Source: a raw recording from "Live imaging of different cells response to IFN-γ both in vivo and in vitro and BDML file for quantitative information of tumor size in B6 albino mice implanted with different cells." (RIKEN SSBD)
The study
Mouse tumour cell lines stably carry a two-promoter interferon sensing probe. Interferon-responsive elements (GAS or ISRE) drive an mCherry-Akaluc fusion, and the constitutive PGK promoter drives nuclear Turquoise-GL as a reference. The dataset also includes whole-body bioluminescence of tumour-bearing mice.

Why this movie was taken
It is one of several culture movies from the untreated arm of a proliferation assay, here Panc02 pancreatic adenocarcinoma cells with the ISRE version. No IFN-γ was added, and there is no treated culture to compare. Left: DIC. Right, same field: cyan is nuclear Turquoise-GL, red is ISRE-driven mCherry-Akaluc; overlap looks whitish. Widefield, 40x, one plane, field 327 µm wide (0.64 µm per pixel). 11 frames, nominally 2 h apart, from 0 to 20.6 h; time since plating is unknown. Single cells cannot always be followed between frames. DIC shading was removed and red lightly smoothed. Red has few counts and is stretched far more than cyan, so visible red does not by itself mean interferon stimulation. There is no registration, fluorescence background or bleaching correction.

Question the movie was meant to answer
Without added IFN-γ, what happens to the number, shape and arrangement of the cells over about 20 h, and do the two reporter signals change?

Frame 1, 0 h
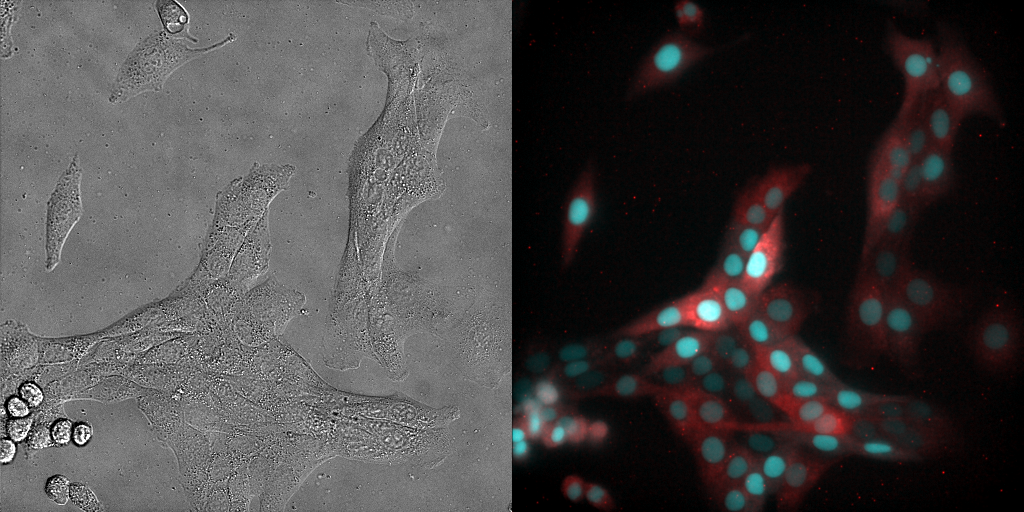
These Panc02 pancreatic carcinoma cells are growing as adherent islands with free substrate still around them, so they have room both to divide and to spread. Roughly 50 to 60 labelled nuclei lie in a large branched island and a narrower neighbouring one. Cells at the island tips extend flat, tapered protrusions, and a few spindle-shaped cells sit alone, which fits a carcinoma line that keeps cell contacts but can also migrate.

Each cell carries a sensor. In other work, interferon receptors act through JAK kinases to activate STAT1-containing complexes; ISGF3, and IRF1 induced after IFN-γ, can bind ISRE and would here drive mCherry-Akaluc. PGK-driven Turquoise-GL marks nuclei independently of that pathway. With no IFN-γ added, the movie tests growth and the reporter's resting behaviour.

mCherry-Akaluc is already detectable, mostly in the cytoplasm, probably as basal promoter leak. Two neighbouring cells in the upper arm of the large island are strong in both reporters, which suggests higher transgene dosage or general expression rather than interferon signalling, although other cells do not match so neatly. The clustered round, refractile cells beside the large island could be mitotic, poorly attached or dying; one frame cannot tell.

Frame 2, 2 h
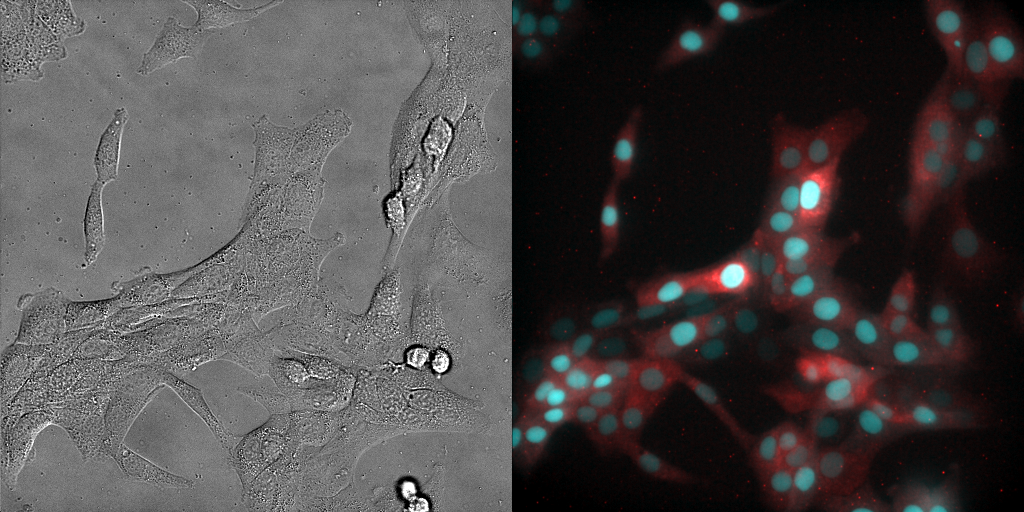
The cells are dividing and rearranging while the reporter stays at rest. The lone spindle cell beside the large island has been replaced by two slim cells joined end to end, each with a smaller nucleus. This is best read as a mother cell that rounded up, divided and respread between frames, although mitosis itself was not caught.

Where the round cells clustered there are now flattened cells with small, Turquoise-bright nuclei. That favours mitotic or newly attaching cells over dying ones, but some may have floated off. Other round cells have appeared on the narrower island and near its lower end; their fate is open.

The islands are remodelling too. The two strong-reporter cells moved from about 40 to 70 µm apart, and a thin cell now bridges open substrate, probably through actomyosin traction and shifting adhesions. These cells stay bright in both reporters, with no general mCherry rise, so there is no sign of interferon signalling. The view has also shifted, so raw nuclear counts cannot measure growth here.

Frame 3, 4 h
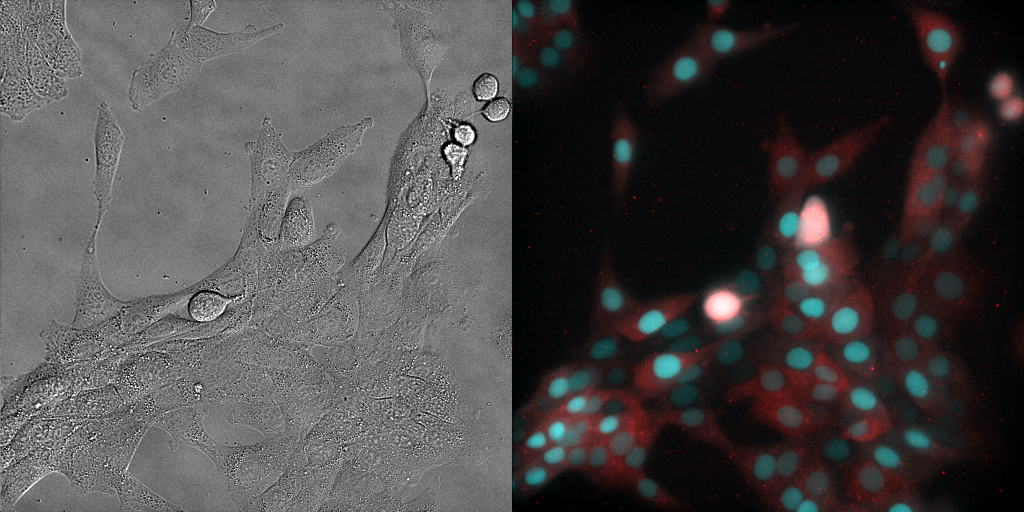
The two strong-reporter cells appear to have entered mitosis. Both have pulled in their flat processes and rounded up, one with a thin tail still attached. Turquoise-GL, confined to their nuclei at 2 h, now overlaps mCherry-Akaluc throughout each cell body. Nuclear envelope breakdown would mix the two proteins this way, while cortical actomyosin tension and loosened adhesions round the cell. Early death with a leaky nucleus is the alternative, but their smooth, unblebbed outlines argue against it; paired daughters would settle it.

Their whiteness is not ISRE induction: a rounded cell puts more protein in the light path. Conversely, the raised, mCherry-bright cells in the lower island have flattened and dimmed, and other cells show no general rise.

The slim sister cells have moved from about 40 to 90 µm apart, still linked by a thin process, and the lower one has spread onto the large island. The two islands are also merging as cells fill the gap between them.

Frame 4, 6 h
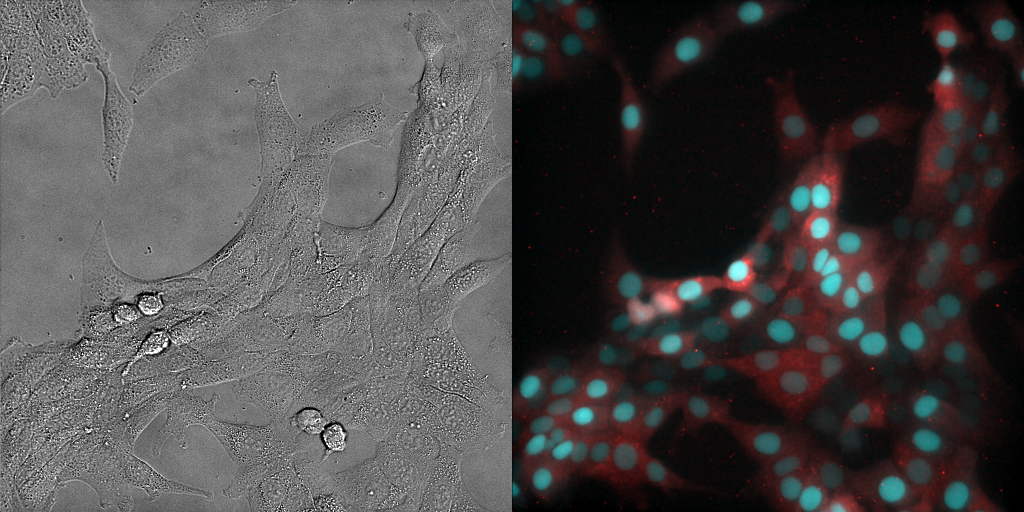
The strong-reporter cell in the island's upper arm has finished mitosis. In its place are two close, flat cells about 20 µm apart, both mCherry-bright, with Turquoise-GL confined to compact nuclei again. That fits re-formed nuclear envelopes and re-import, and makes early death unlikely. The second rounded cell has probably divided too: a bright respread cell sits near its site, but a neighbour about 30 µm away is less certainly its sister. Close, small nuclei nearby hint at other divisions. mCherry-Akaluc stays bright in the likely daughters, as inheritance predicts, with no general rise suggesting ISRE activation.

The slim sisters have lost their visible tether. The upper now touches the corner island, while the lower keeps a short spike, consistent with traction breaking or retracting the link. The upper arm has met the neighbouring island, enclosing a gap with smooth, curved edges, probably under actomyosin tension.

The four round cells by that island are gone from there. Of the new round cells elsewhere, one pair has almost no reporter signal, so death or non-expression is possible.

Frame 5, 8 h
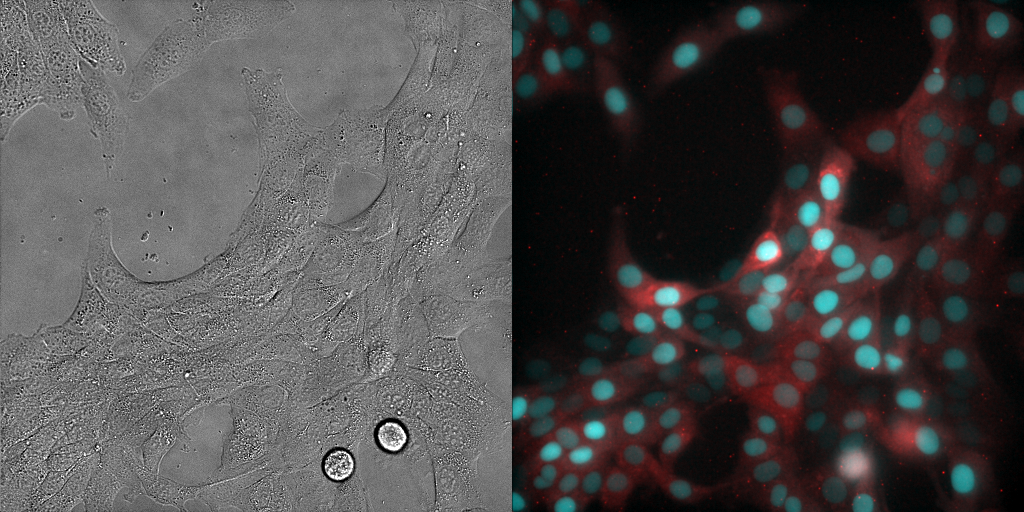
Most of the cells that were round at 6 h have completed division and rejoined the sheet. The bright pair at the island's left edge is gone, and two flat cells with compact nuclei about 19 µm apart lie just below its site, as expected for daughters rebuilding adhesions. Likewise, where the nearly reporter-free round pair sat, two flat cells carry faint Turquoise nuclei. They are probably low-expressing daughters, so my suggestion of death or non-expression now looks unlikely.

The possible strong-reporter sisters have separated from about 33 to 70 µm along the island edge, joined by a thin process. Spreading cells are also shrinking the enclosed gap, probably by crawling and pulling on its margin.

Two new round, highly refractile cells sit above the sheet: one mixes both reporters, while the other shows mainly mCherry-Akaluc. Mitosis or detachment could explain them. A nearby small, lobed nucleus is either newly divided or dying. Elsewhere mCherry-Akaluc shows no general rise.

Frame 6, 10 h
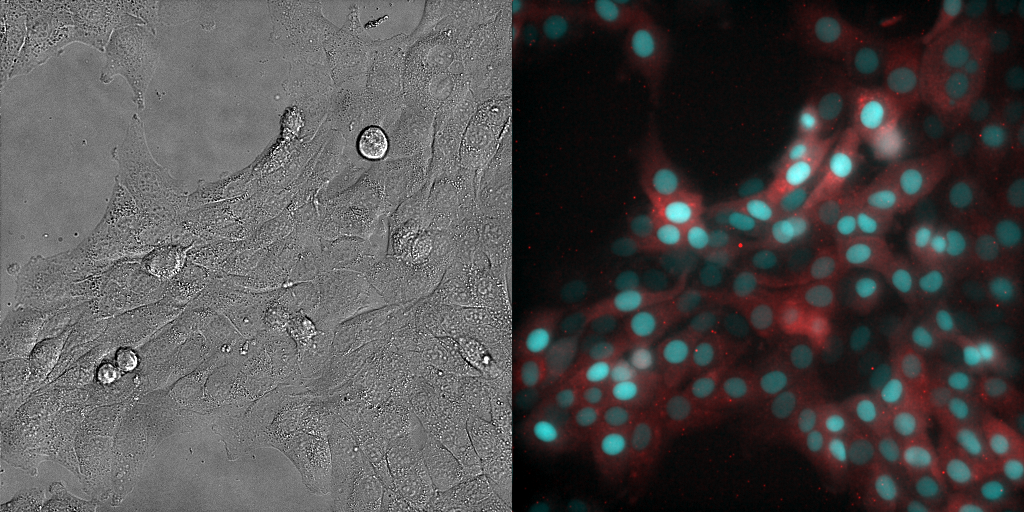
A wave of divisions is now adding cells to the crowded sheet, with several caught near their end. Two touching round cells about 14 µm apart carry both reporters diffusely, as expected at cytokinesis before nuclear import recovers. On the upper arm, one nucleus between the strong-reporter cells has given way to two small, Turquoise-bright ones about 21 µm apart in raised bodies, probably daughters. The brightest mCherry patch is also a raised pair, about 18 µm apart, where a cell with a weak Turquoise nucleus lay. Inheritance and cell thickness can explain it without ISRE activation; mCherry-Akaluc shows no general rise.

The two refractile cells from 8 h are gone from their sites; respreading after division or detachment both remain possible. A new one sits by the upper arm.

Cells have largely covered the enclosed gap. Facing tips of the main and corner islands, about 26 µm apart at 8 h, now almost touch, probably through protrusion and crawling.

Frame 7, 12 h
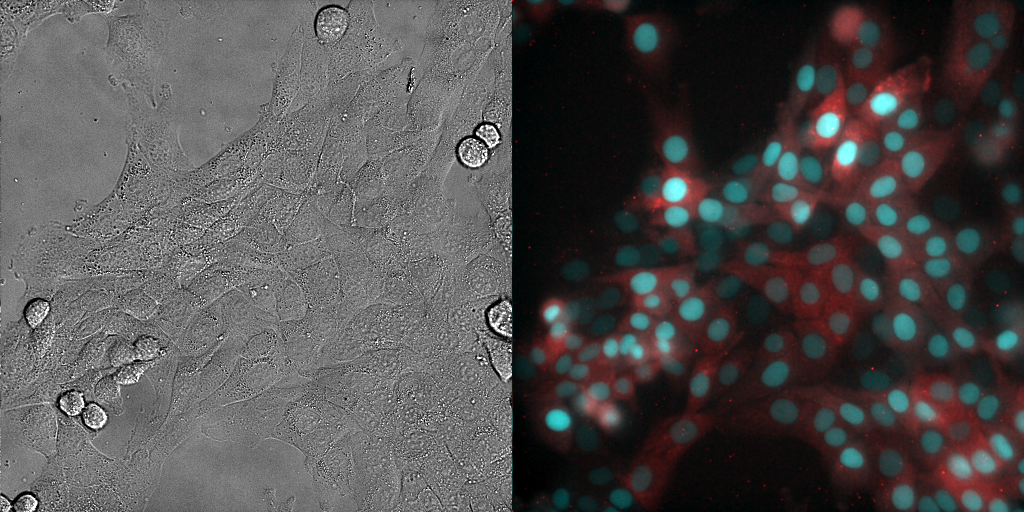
The sheet is still turning out divisions, and several cells rounded at 10 h have resolved. Where one refractile cell sat beside a strong-reporter cell, two compact Turquoise nuclei now lie about 17 µm apart in flattened cells, good evidence that it was mitotic. The small-nucleus pair on the upper arm has probably respread too, with larger nuclei now further apart.

The raised mCherry patch has flattened into broad, dim cells with weak Turquoise nuclei. Its earlier brightness was therefore mostly cell thickness, not ISRE induction, and the sheet still shows no general mCherry rise.

At the island's lower left, small bright nuclei crowd together in raised cells, suggesting clustered divisions. A small gap has opened beside them, probably as rounding cells withdraw. New round cells and pairs elsewhere could be dividing or detaching.

One strong-reporter cell has crawled about 27 µm along the arm, relative to the other two, to join them, and the main and corner islands now appear to be in contact.

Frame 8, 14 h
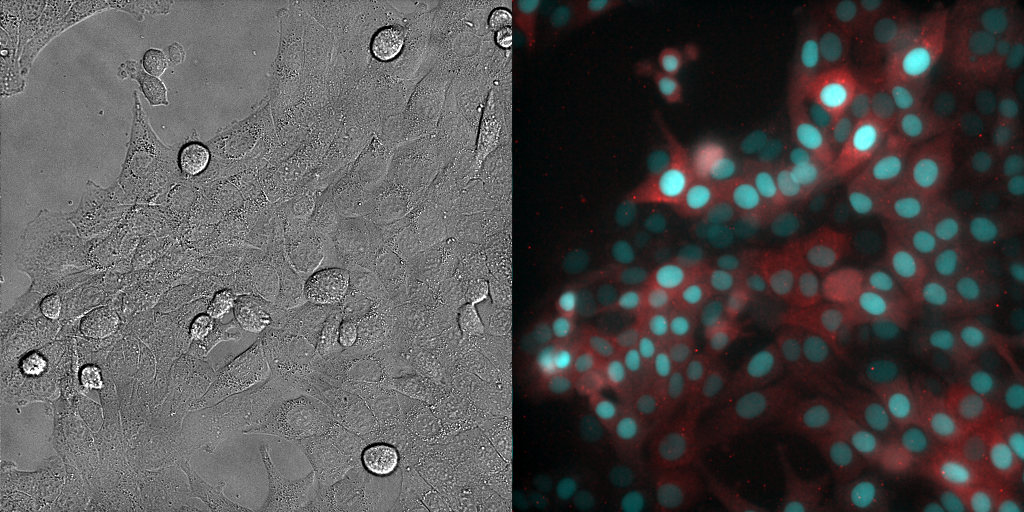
The contact between the main and corner islands has broken, probably because cells at the junction rounded for mitosis. The corner island's tip cell of 12 h is gone from its place, and two small raised cells about 15 µm apart stand in the gap, touched by a thin process from the main island. Their compact nuclei each hold about half the tip cell's Turquoise signal, so they are very probably its daughters, and the small bleb-like bodies beside them need not mean death. A round cell with both reporters diffuse stands on the nearby edge.

Inside the sheet, one of the broad, weak-Turquoise cells has rounded in place. Its nucleus has given way to diffuse signal through a thicker, mCherry-brighter body, while its flat neighbours stay dim, so this is mitosis, not ISRE induction.

Many of the crowded small nuclei at lower left now lie in flatter cells, supporting the clustered divisions, and the gap beside them has been covered. A separate small gap has opened about 60 µm further into the sheet, beside newly raised, refractile cells. The three strong-reporter cells are spreading apart, two from about 22 to 33 µm, so cells still move within the crowded sheet. mCherry shows no general rise.

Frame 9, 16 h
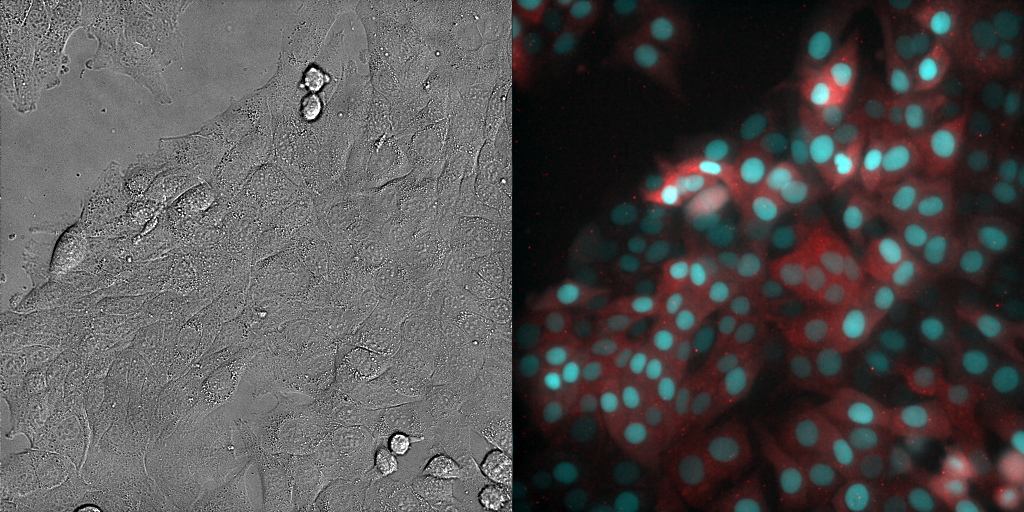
The strong-reporter lineage has gone through another round of division. Each of the four strong-reporter nuclei followed since 8 h has given way to two compact ones, each with roughly half the Turquoise signal, as partition of nuclear protein between daughters predicts. In the upper arm one pair lies about 19 µm apart in a shared mCherry-bright area, and a neighbouring pair, about 20 µm apart, has one nucleus still lobed, as when an envelope has just re-formed. The cell at the island edge and the one further up the arm have each become two nuclei about 30 µm apart. The steady count of four supports descent from the 4 h mitoses, giving a cycle of only about 10 to 12 h, probably near-synchronous because the cells are close kin.

The weak-Turquoise cell that rounded inside the sheet has resolved into two flat cells with nuclei about 20 µm apart, confirming mitosis. mCherry around this patch's nuclei is about 30% brighter than at 14 h as its cells pack closer, so thickness is a likelier cause than ISRE induction.

At lower left, the refractile cells have gone and flat cells cover the small gap, probably by respreading. The blebbed pair between the islands has respread into the corner island's flat margin as two intact cells with nuclei about 20 µm apart, so it was a division, not a death. The rest of the sheet shows no general mCherry rise.

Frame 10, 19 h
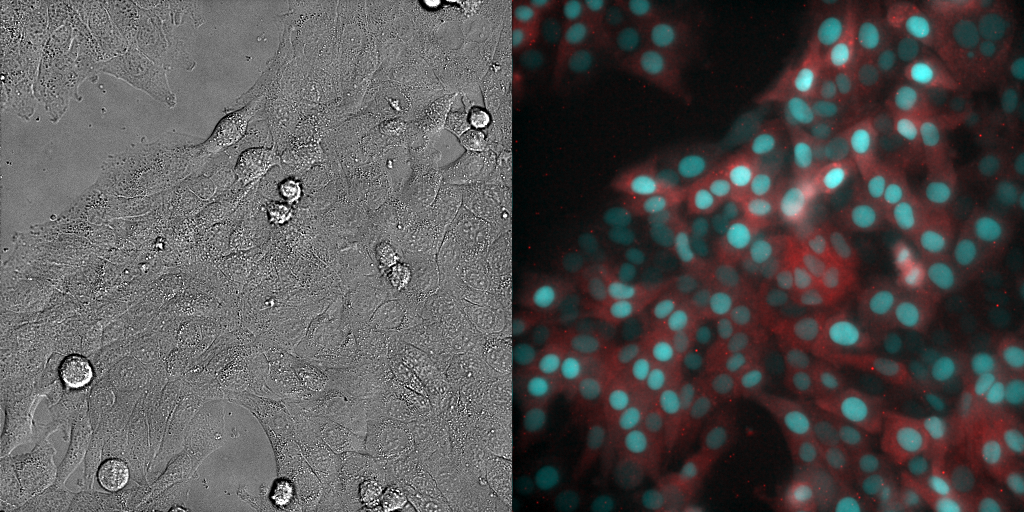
The sheet keeps dividing while its earlier round cells respread. The raised, whitish cells at lower right have given way to flat cells with paired, compact Turquoise nuclei, and the round edge cell has probably become two daughters. In the upper arm, the likely new sisters have moved from about 18 to 27 µm apart. Their mCherry-Akaluc has dimmed as they flattened, so cell thickness probably explains much of its earlier brightness.

Inside the sheet, a raised mCherry-bright pair with small nuclei about 14 µm apart fits late mitosis. The weak-Turquoise patch now holds about seven nuclei instead of five, one notched, suggesting local divisions within one low-Turquoise lineage. Two large, smooth round cells at lower left may be in mitosis.

A blebbed refractile pair lies over the sheet and could be dying; its blurred haze is not ISRE induction. Smooth-edged gaps nearby suggest traction or rounding still pulls the sheet open. mCherry shows no general rise.

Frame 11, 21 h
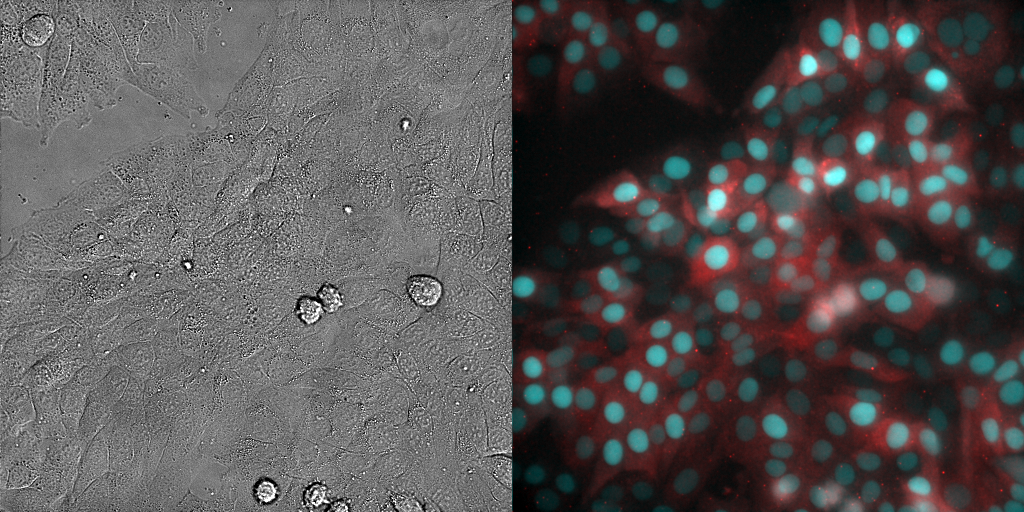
The untreated sheet ends the movie still growing and closing its gaps. The two smooth round cells at lower left have gone and flat cells occupy their sites, which favours mitosis and respreading, though no daughter pair is certain. Cells have largely covered the smooth-edged gaps, and the corner and main islands have again extended flat margins until they nearly touch, probably by lamellipodial crawling. New smooth round cells, one on the corner island, suggest division continues.

The mCherry-bright pair of 19 h has gone, and two flat cells with Turquoise nuclei about 28 µm apart now flank its site, with signals like those of the pair, which supports late mitosis. The blebbed pair's site likewise holds two compact, Turquoise-bright nuclei, so it too was probably dividing rather than dying. A new refractile pair, bright in both reporters, stands where a strong Turquoise nucleus lay at 19 h and is probably that cell's division; its blebs alone do not show death.

The weak-Turquoise patch looks more broken up, but mCherry around its nuclei has not fallen. One strongly Turquoise cell about 50 µm away looks brighter around an intact nucleus, but its neighbours do not follow. At least 160 nuclei now fill the shifting view, with no general change in the mCherry to Turquoise ratio: these cells proliferate and merge while ISRE output stays near basal.

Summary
Panc02 cells grow as adherent islands that divide, crawl and merge, while each cell's sensor reports ISRE output (mCherry-Akaluc) against PGK-driven nuclear Turquoise-GL. At 0 h about 60 nuclei lay in separate islands, with a few spindle cells outside. Cells repeatedly rounded up with both reporters mixed through the cell body, as expected after nuclear envelope breakdown. Many resolved into close, flat pairs with compact Turquoise nuclei, in several cases each with about half the mother's Turquoise. The clearest sequences are a strong-reporter cell, round at 4 h and paired at 6 h, a weak-Turquoise cell doing the same from 14 to 16 h, and the corner island's tip cell, which became a blebbed pair at 14 h and two flat cells at 16 h.

Meanwhile the islands merged, enclosing a gap at 6 h that cells had largely covered by 10 h. The main and corner islands nearly touched at 10 h, appeared joined at 12 h, parted by 14 h and approached again by 21 h. Blebbed round pairs that could be followed mostly resolved into probable daughters; no death was established. mCherry brightened locally when cells rounded or packed together and dimmed as they flattened, so much of that change probably reflects thickness.

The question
The movie answers this partly. The cells multiply, from about 60 to at least 160 detected nuclei. Within the area shared from 10 to 21 h, nuclei rose by about 40%, a net gain that mixes division with cells entering or leaving. Shape cycles between flat and round, and scattered islands (0 h) become a nearly continuous sheet (16 to 21 h) with a remaining gap. Neither reporter changes generally: median mCherry beside nuclei and median nuclear Turquoise drift up by about 20% and 15% on the display scale, alongside more haze over cell-free substrate, and their ratio stays near 0.8. Two other untreated fields also multiply about threefold with no mCherry rise from start to end. A small drift is not excluded without background and bleaching correction. With no IFN-γ culture, the movie cannot show that the sensor responds or that IFN-γ alters proliferation.

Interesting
1. A patch with weak Turquoise nuclei but readily visible mCherry grew from about five nuclei to seven (16 to 19 h), while strong-reporter cells are bright in both. Expression ratios may be inherited, through integration site or PGK silencing. I am moderately sure. Subcloning, copy-number assays and IFN-γ dose curves per clone would test whether Turquoise is a fair reference.

2. Two strong-reporter cells rounded at 4 h; four strong nuclei were present from 8 to 14 h, their Turquoise rising by about a third, and by 16 h there were eight, each with about half. This suggests a nearly synchronous lineage with a 10 to 12 h cycle, faster than the sheet's net growth. Confidence is moderate, because frames are 2 h apart and the brightest nuclei reach the display limit. Imaging every 10 minutes with a FUCCI cell-cycle reporter and lineage tracking would decide.

3. The gap enclosed at 6 h had smooth, curved edges and closed within about 4 h, whereas the main and corner islands lost contact as the bridging tip cell divided. Edge tension and crawling may close small gaps, while mitotic rounding breaks weak bridges. Closure, and the division at the bridge, are well supported; the mechanism is a guess. LifeAct imaging, with myosin, Rac/Arp2/3 or mitotic-entry inhibitors, would separate these.

